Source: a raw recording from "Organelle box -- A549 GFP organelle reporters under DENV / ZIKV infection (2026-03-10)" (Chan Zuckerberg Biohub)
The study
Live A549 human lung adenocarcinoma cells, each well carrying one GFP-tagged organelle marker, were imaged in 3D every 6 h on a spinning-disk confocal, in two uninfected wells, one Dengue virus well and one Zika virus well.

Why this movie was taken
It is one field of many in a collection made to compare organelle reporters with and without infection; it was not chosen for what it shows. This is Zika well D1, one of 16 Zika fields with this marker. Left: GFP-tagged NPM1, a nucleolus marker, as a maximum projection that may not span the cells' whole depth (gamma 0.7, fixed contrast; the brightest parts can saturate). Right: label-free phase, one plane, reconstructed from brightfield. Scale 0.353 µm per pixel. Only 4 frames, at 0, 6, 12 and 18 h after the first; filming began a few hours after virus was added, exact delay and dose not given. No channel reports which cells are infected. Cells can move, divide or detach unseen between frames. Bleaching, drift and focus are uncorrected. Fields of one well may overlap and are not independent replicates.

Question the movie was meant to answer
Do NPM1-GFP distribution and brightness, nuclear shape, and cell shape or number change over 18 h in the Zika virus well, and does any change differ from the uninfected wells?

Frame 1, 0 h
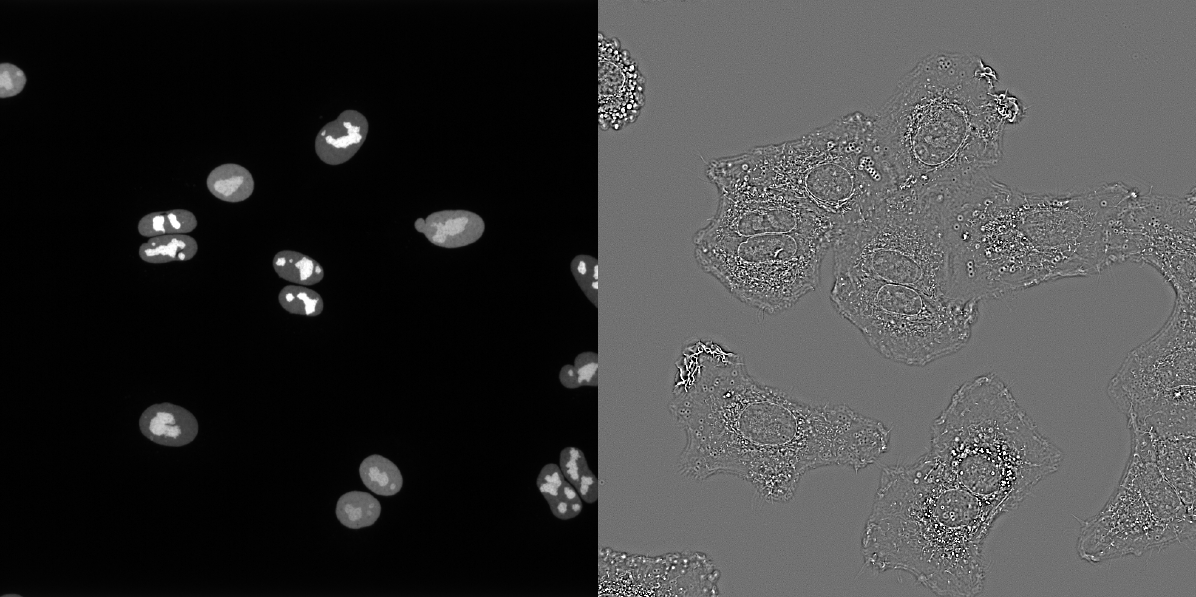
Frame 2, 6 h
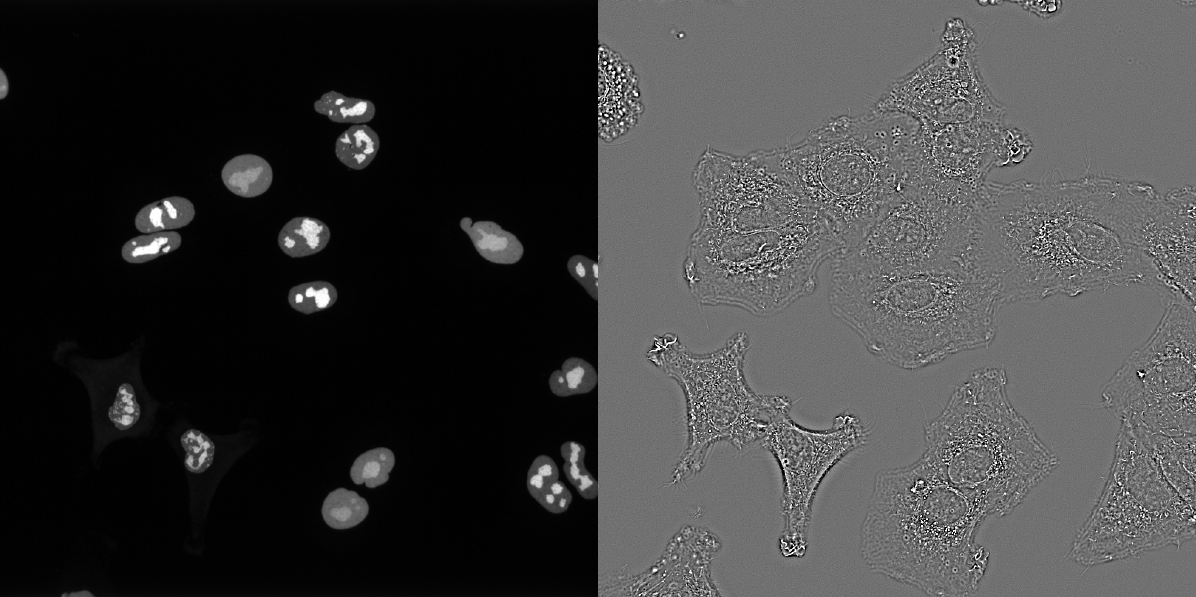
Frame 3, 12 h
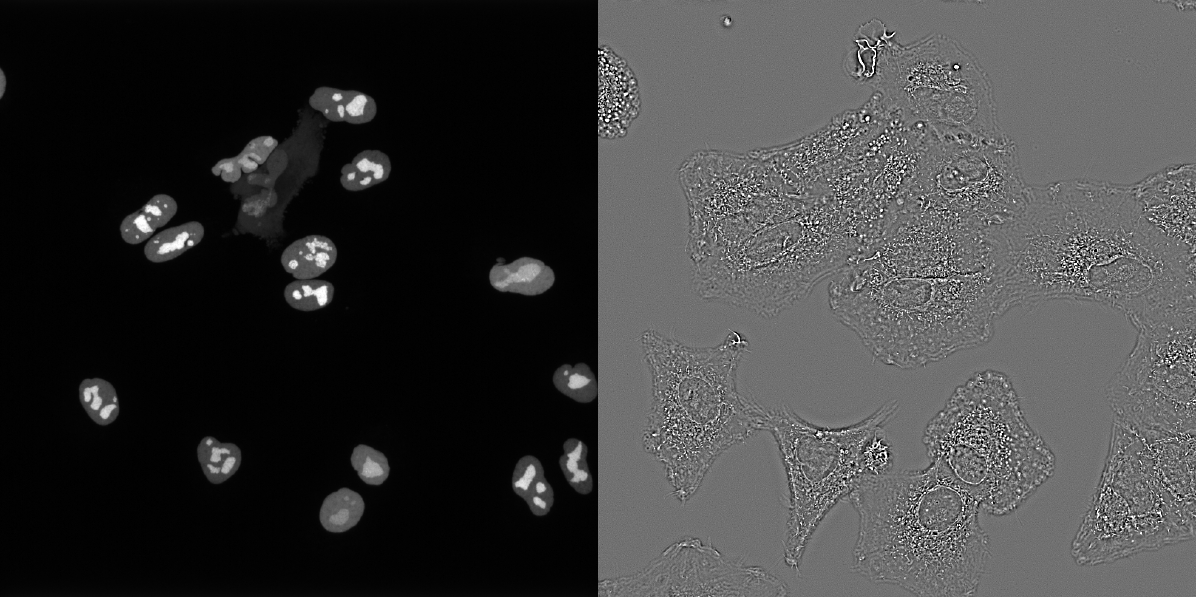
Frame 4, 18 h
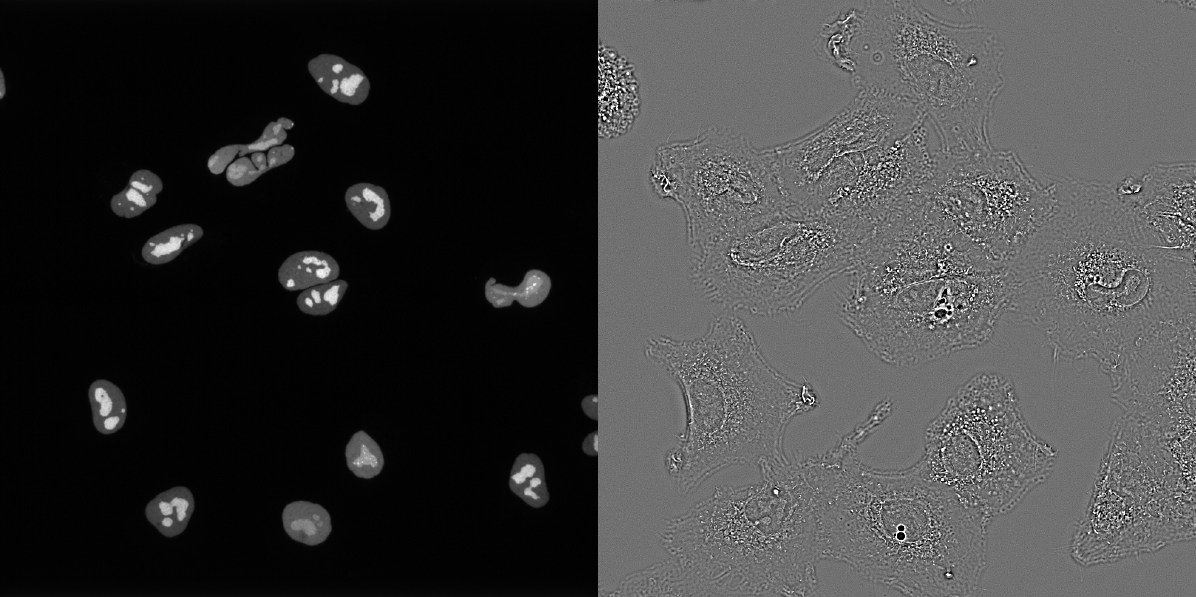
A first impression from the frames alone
Budded nucleus progresses to a two-lobed form wrapped around granular cytoplasm. Seen: one nucleus with a small bud at 0 and 6 h has a dented side and small dim body at 12 h, then two unequal lobes joined by a thin waist at 18 h, with bright specks in the larger lobe. Phase shows coarse granular material in the concavity. No rounding or division was captured. Inference: a perinuclear replication compartment, centrosome-directed cytoskeletal force, or an incomplete division or bridge could constrict it. The pre-existing bud suggests a weak or damaged envelope that set the site or predisposed the nucleus.

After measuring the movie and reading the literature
Zika-well nucleus bends around a granular cluster
In one cell from a Zika-treated well, a nucleus that already had a small bud folded over 18 hours into two lobes around a granular patch of cytoplasm, probably the bean-shaped nucleus already described beside Zika's replication compartment, although whether this cell was infected is untested.

What could not be tested comes first. Nothing here marks infection, ER, centrosome or vimentin, so the cause of this nuclear shape is inferred.

The first reader's description holds for one nucleus in 4 of 4 frames. It carries a small bud at 0 and 6 h, is slightly dented at 12 h, and at 18 h is two lobes joined by a waist about 5 µm wide. Solidity runs 0.97, 0.94, 0.945, 0.80 and area 254 to 209 µm², so most of the change falls in the last interval. The main dent is about 22, 51, 78 and 323 px and at 18 h does not depend on threshold. GFP is a maximum projection, but the single-plane phase outline shows the same lobes. The NPM1 specks are brighter at 18 h, not more numerous.

Granular cytoplasm is one-sided from the first frame and by 12-18 h lies within 10 degrees of the dent, with 28-fold more texture there. With labels hidden and tiles shuffled, 13 of 47 Zika-well objects were lobed at 18 h against 3 of 49 in three uninfected fields. I had seen many of these nuclei before, and there is one Zika well, so this is enrichment in a well, not proof of a viral effect.

Best explanation, about 65%: a Zika replication compartment gathered at the centrosome folds an interphase nucleus. This is known. In SNB19 cells the adjacent nucleus is 'typically distorted into a concave bean-like shape' as viroplasms mature between 12 and 24 h (PMC8699624), and in A549 Zika vesicles cluster on one side at the microtubule-organizing centre (PMC13288479).

Several measurements go against it. Granules and dent were aligned in 17 of 23 lobed Zika objects, but 6 pointed away, and 3 of 3 lobed uninfected objects were aligned too. Mildly dented uninfected nuclei show the same bias (ratio 2.5 versus 2.1). In the main movie's other lobed object the main defect faced away from the granules. So granules in a hollow do not indicate infection. Vimentin occupies such hollows without virus (PMC11647624). A second notch on the far side is not explained by a one-sided push. Failed mitosis is less likely (about 7%), but the largest change sits in an unfilmed 6 h gap.

The bud ends as a nub at the rim of the hollow, and two other Zika-well nuclei lobed without one, so it is not shown to have set the site.

What is left as new is one live sequence to a two-sided pinch with brighter NPM1 specks. That is too little to separate it from the known bean shape. Staining for dsRNA/NS3, centrosome and vimentin at 18 h would decide.

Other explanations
1. Ordinary A549 nuclear dysmorphia shaped by centrosome/Golgi and vimentin, unrelated to virus, about 20%. For: vimentin gathers at nuclear concavities and is needed for TGF-beta-induced dysmorphia in A549 (PMC11647624); mildly dented uninfected nuclei (solidity 0.90-0.95, 12-18 h) show at least the same granule bias, ratio 2.5 (n=13) versus 2.1 in Zika (n=16); 3 of 3 lobed uninfected objects aligned; a control nucleus lobed between 12 and 18 h (unf1_11). Against: 3 of 49 versus 13 of 47 at 18 h. The same cytoskeleton may also act in infected cells.
2. Failed mitosis, slippage or chromatin bridge, about 7%. For: 6 h gaps, and most of the change falls within the single 12-18 h gap; two notches resemble a bridge. Against: one nucleus throughout, dent and granules aligned already at 12 h, no flattening or cytoplasmic NPM1 at 18 h, area falls.
3. Early death or stress, about 7%. For: area -18%, brighter specks. Against: cell still spread, smooth outline, no fragments.
4. Pre-existing bud as the cause or site: untested as predisposition; not supported as site, since the nub ends at the rim and two followed nuclei in ZIKV_11 (tracks A, C) lobed with no discrete bud at 0 h. No census of budded nuclei was made.
5. Overlap, threshold, saturation, focus or projection making the two-lobed shape: about 1%, given matching phase outline and threshold checks.

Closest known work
Nearest: PMC8699624 (opened): Zika viroplasm beside the nucleus, which is typically distorted into a concave bean-like shape; mature viroplasms 23% at 12 h, 79% at 24 h; microtubules and centrosome at the core. Same: geometry and timing. Differs: SNB19, fixed, virus-stained; the passages read do not follow a nucleus over hours, have no pre-existing bud and no nucleolar marker.
PMC13288479 (opened): Zika and West Nile vesicles cluster on one side at the MTOC with vimentin and microtubule cages in A549. Same cell type; passages read do not report nuclear folding.
PMC13517270 (opened): NS3 alone makes a replication-compartment-like structure; shape varies by strain.
PMC11647624 (opened): vimentin at nuclear concavities; dysmorphia in A549 without virus. Rival or intermediary.
PMC10766649 (opened): SUN2 links cytoskeleton remodelling to Zika replication organelles; no shape result in passages read.
PMC12968617 (opened): vimentin aggregates near the nucleus in dengue-infected cells.
PMC7381349, PMC8435300, PMC11796389, PMC5303270 (opened): no nuclear folding found in the passages matched.
Cortese 2017 Cell Rep: cited within the above, not opened.
Left as new: only the live sequence to a two-sided pinch with brighter NPM1 specks, n = 1.

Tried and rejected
Overlap or threshold artefact as the cause of the two lobes (rejected). Bud as the site of the constriction (not supported). Granule-dent alignment as a virus-specific sign (rejected: 17 of 23 Zika but also 3 of 3 uninfected, and mildly dented controls). Raw low-solidity counts as lobing rates (rejected: touching pairs, mitotic and newly divided cells; replaced by hidden-label scoring). My first unblinded pooled count at 12-18 h, about 23 of 94 versus 3 of 93, is superseded because it counts the same cells at two times. A check failed on a syntax error and gave no result. Bilobed Zika nuclei beyond the bean shape: none found in 10 title-and-abstract searches.

